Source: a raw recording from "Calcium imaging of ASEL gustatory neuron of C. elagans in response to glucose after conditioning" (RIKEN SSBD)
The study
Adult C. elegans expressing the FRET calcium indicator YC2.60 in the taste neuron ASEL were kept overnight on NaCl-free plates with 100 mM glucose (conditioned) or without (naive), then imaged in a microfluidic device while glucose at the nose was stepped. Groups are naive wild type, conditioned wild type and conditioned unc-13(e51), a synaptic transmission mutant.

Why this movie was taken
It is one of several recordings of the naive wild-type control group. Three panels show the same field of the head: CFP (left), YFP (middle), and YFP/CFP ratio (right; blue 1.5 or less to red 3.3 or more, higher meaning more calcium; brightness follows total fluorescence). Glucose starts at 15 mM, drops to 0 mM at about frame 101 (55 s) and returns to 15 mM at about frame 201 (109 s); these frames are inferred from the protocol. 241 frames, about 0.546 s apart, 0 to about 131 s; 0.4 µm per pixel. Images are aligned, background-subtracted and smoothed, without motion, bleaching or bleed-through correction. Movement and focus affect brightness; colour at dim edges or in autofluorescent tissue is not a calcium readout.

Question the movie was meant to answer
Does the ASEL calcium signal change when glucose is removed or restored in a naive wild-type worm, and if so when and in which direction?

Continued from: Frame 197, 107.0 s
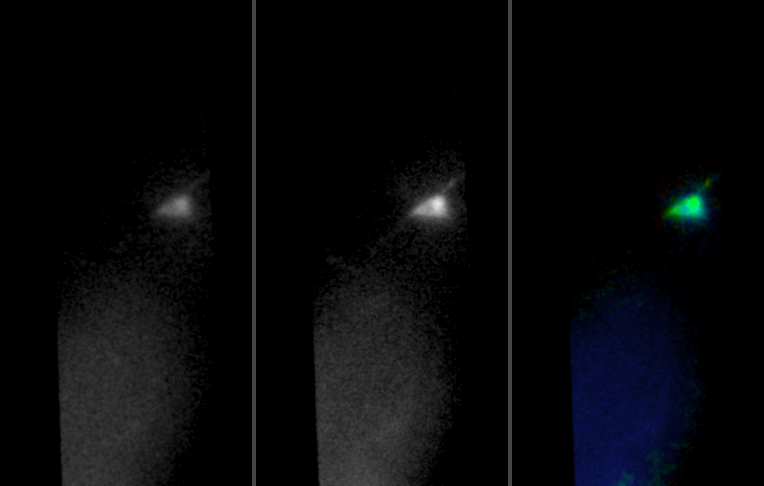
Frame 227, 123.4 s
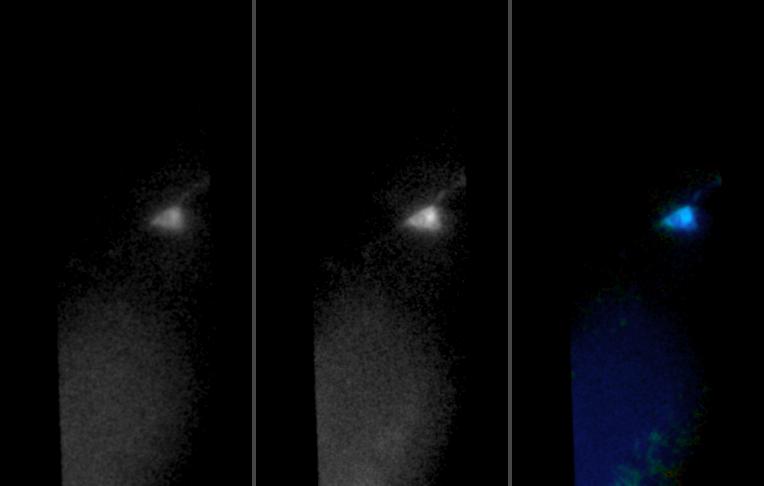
ASEL's calcium rises once more at about the scheduled return of glucose, then falls through the level it had held for about 25 s and settles near rest. After a slow creep to about 2.3, the soma's ratio jumps to 2.5 within one frame at 109.2 s, with CFP dimmer and YFP steady, and holds there to about 110 s. It is down to 2.2 by 112.4 s, near 2.0 at 115.2 s and 1.9 at 117.9 s, and reaches about 1.8 by 120.6 to 123.4 s. The dendrite next to the soma follows, and the autofluorescent tissue keeps its low ratio.

The jump coincides with the inferred switch frame and precedes the head's largest move, so it is a real FRET rise, but its cause is open: a last re-firing, a mechanical effect of the switch or a brief response to glucose. The three other naive worms examined show no clear rise then. The fall is about six times steeper than the earlier drift, and those three worms also fall after this time. Restored glucose therefore probably removes the lingering drive, closing calcium channels so that pumps win. A conditioned worm returned to rest before restoration, however, so the response can also end without it.

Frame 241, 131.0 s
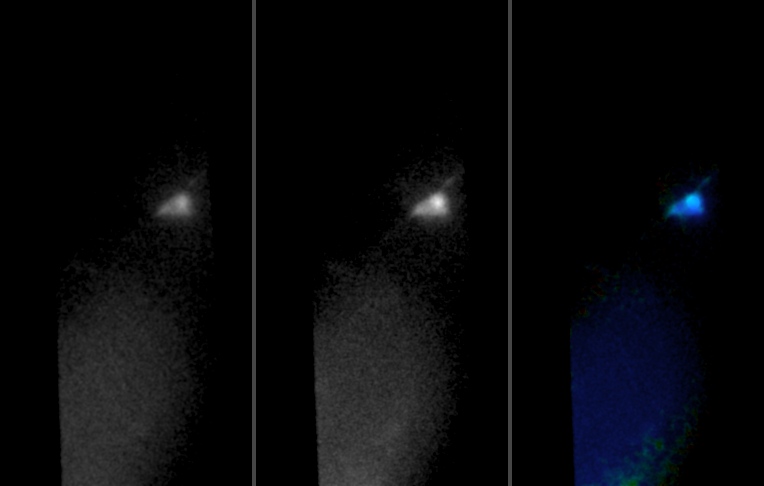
ASEL stays near its resting calcium level to the end of the recording, with no new firing under restored 15 mM glucose. The soma's ratio remains between about 1.7 and 1.8 from 123.4 to 131.0 s, the same as just before glucose removal. A higher streak along one margin at 128.3 s, with a lower ratio opposite, fits a small misalignment of the channels rather than a calcium gradient. The slightly higher ratio in the rounded core at 131.0 s is within the flicker. The dendrite is mostly low where visible. The autofluorescent tissue has gained YFP signal slowly and patchily over the recording without following ASEL's rises, so it does not alter this reading.

Resting influx and extrusion are probably balanced again. This quiet lasts only about 10 s, so it supports, but does not prove, that restored glucose ended the lingering drive.

In this naive worm, ASEL's calcium rises strongly around scheduled removal, stays partly raised at 0 mM, and falls to rest within about 10 s of scheduled restoration. Three other naive worms show the same order of events, though one has not fully returned to rest by the end, so an OFF-type response is well supported despite the unprompted early bout. Direct sensing of glucose and switch effects remain untested.

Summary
ASEL's calcium reflects influx, probably through voltage-gated channels opened by depolarization, set against removal by pumps; calcium-bound YC2.60 raises YFP/CFP. Under scheduled 15 mM glucose, ASEL starts near rest (ratio about 1.85), then fires an unprompted bout: its ratio jumps at 6.6 s, climbs in steps to peaks of about 2.4 at 14.2 and 17.5 s, and returns near baseline by about 28 s. It stays quiet to 54.6 s.

As glucose removal is due, calcium climbs from 55.1 s to a ratio of about 3.2 by 57.9 s, near the display limit, holds to about 65.5 s, then falls to 2.6 by 69.9 s. It rises again to 2.9 around 72 s and to 2.7 at 87.9 s, then wavers at 2.1 to 2.3. After a small jump at 109.2 s, at scheduled restoration, calcium falls to about 2.0 by 115.2 s and rests at about 1.8 from 120 to 131 s. CFP dims while YFP stays bright or brightens at the main rises, the dendrite next to the soma follows the soma, and head moves as large as any in the movie change the ratio by at most 0.1, so motion is not the cause.

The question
Yes. At scheduled removal, calcium rises within about 3 s (frames 101–106, 54.6–57.3 s) from a quiet baseline (frames 70–100), more strongly and for longer than in the early bout. It stays partly raised at 0 mM (for example frame 179, 97.2 s). At restoration, a small brief rise (frame 201, 109.2 s) gives way to a fall to rest (frames 205–221, 111.4–120.1 s). This is an OFF-type pattern. By itself the movie cannot exclude coincidence, because the early bout (frames 13–33) rose and cleared without a scheduled step. However, three other naive worms from the dataset jump within the same second, are still raised just before restoration, and fall after it. A conditioned *unc-13* worm also jumps at removal, so UNC-13-dependent synaptic release is probably not essential, though peptides and gap junctions are not excluded. The fall is less securely tied to glucose, since a conditioned wild-type worm returned to rest before restoration. The step times are inferred, and flow or osmotic effects of switching are not controlled for.

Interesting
1. ASEL fires a stepwise bout in constant glucose (7–18 s). It may be intrinsically excitable, receive input from other neurons, or respond to excitation light. In other work ASEL gives all-or-none depolarizations that need the calcium channel EGL-19 (PMC6401061), which could produce such steps. The bout is certain, and another naive worm has a larger one before removal; the cause is unknown. Longer no-step recordings, varied light intensity and naive *unc-13*, *unc-31* and *egl-19* mutants could separate these.

2. ASEL repeatedly returns to a raised calcium level at 0 mM, instead of to rest, and re-fires from it. A small sustained influx may keep signalling the absence of glucose after the initial transient. The raised level is certain and recurs in the three other naive worms; its dependence on glucose is moderately supported. Varying the 0 mM duration, adding osmolarity-matched and mock switches, and testing *tax-4* and *egl-19* mutants would help.

3. ASEL's calcium jumps briefly at the frame where glucose is due back, before it falls. It could be a last re-firing, a mechanical effect of the switch or a short response to glucose. The rise is real, but confidence in a link to the step is low, since the three other naive worms show none clearly. Mock switches and repeated restoration steps in the same worm would test it.

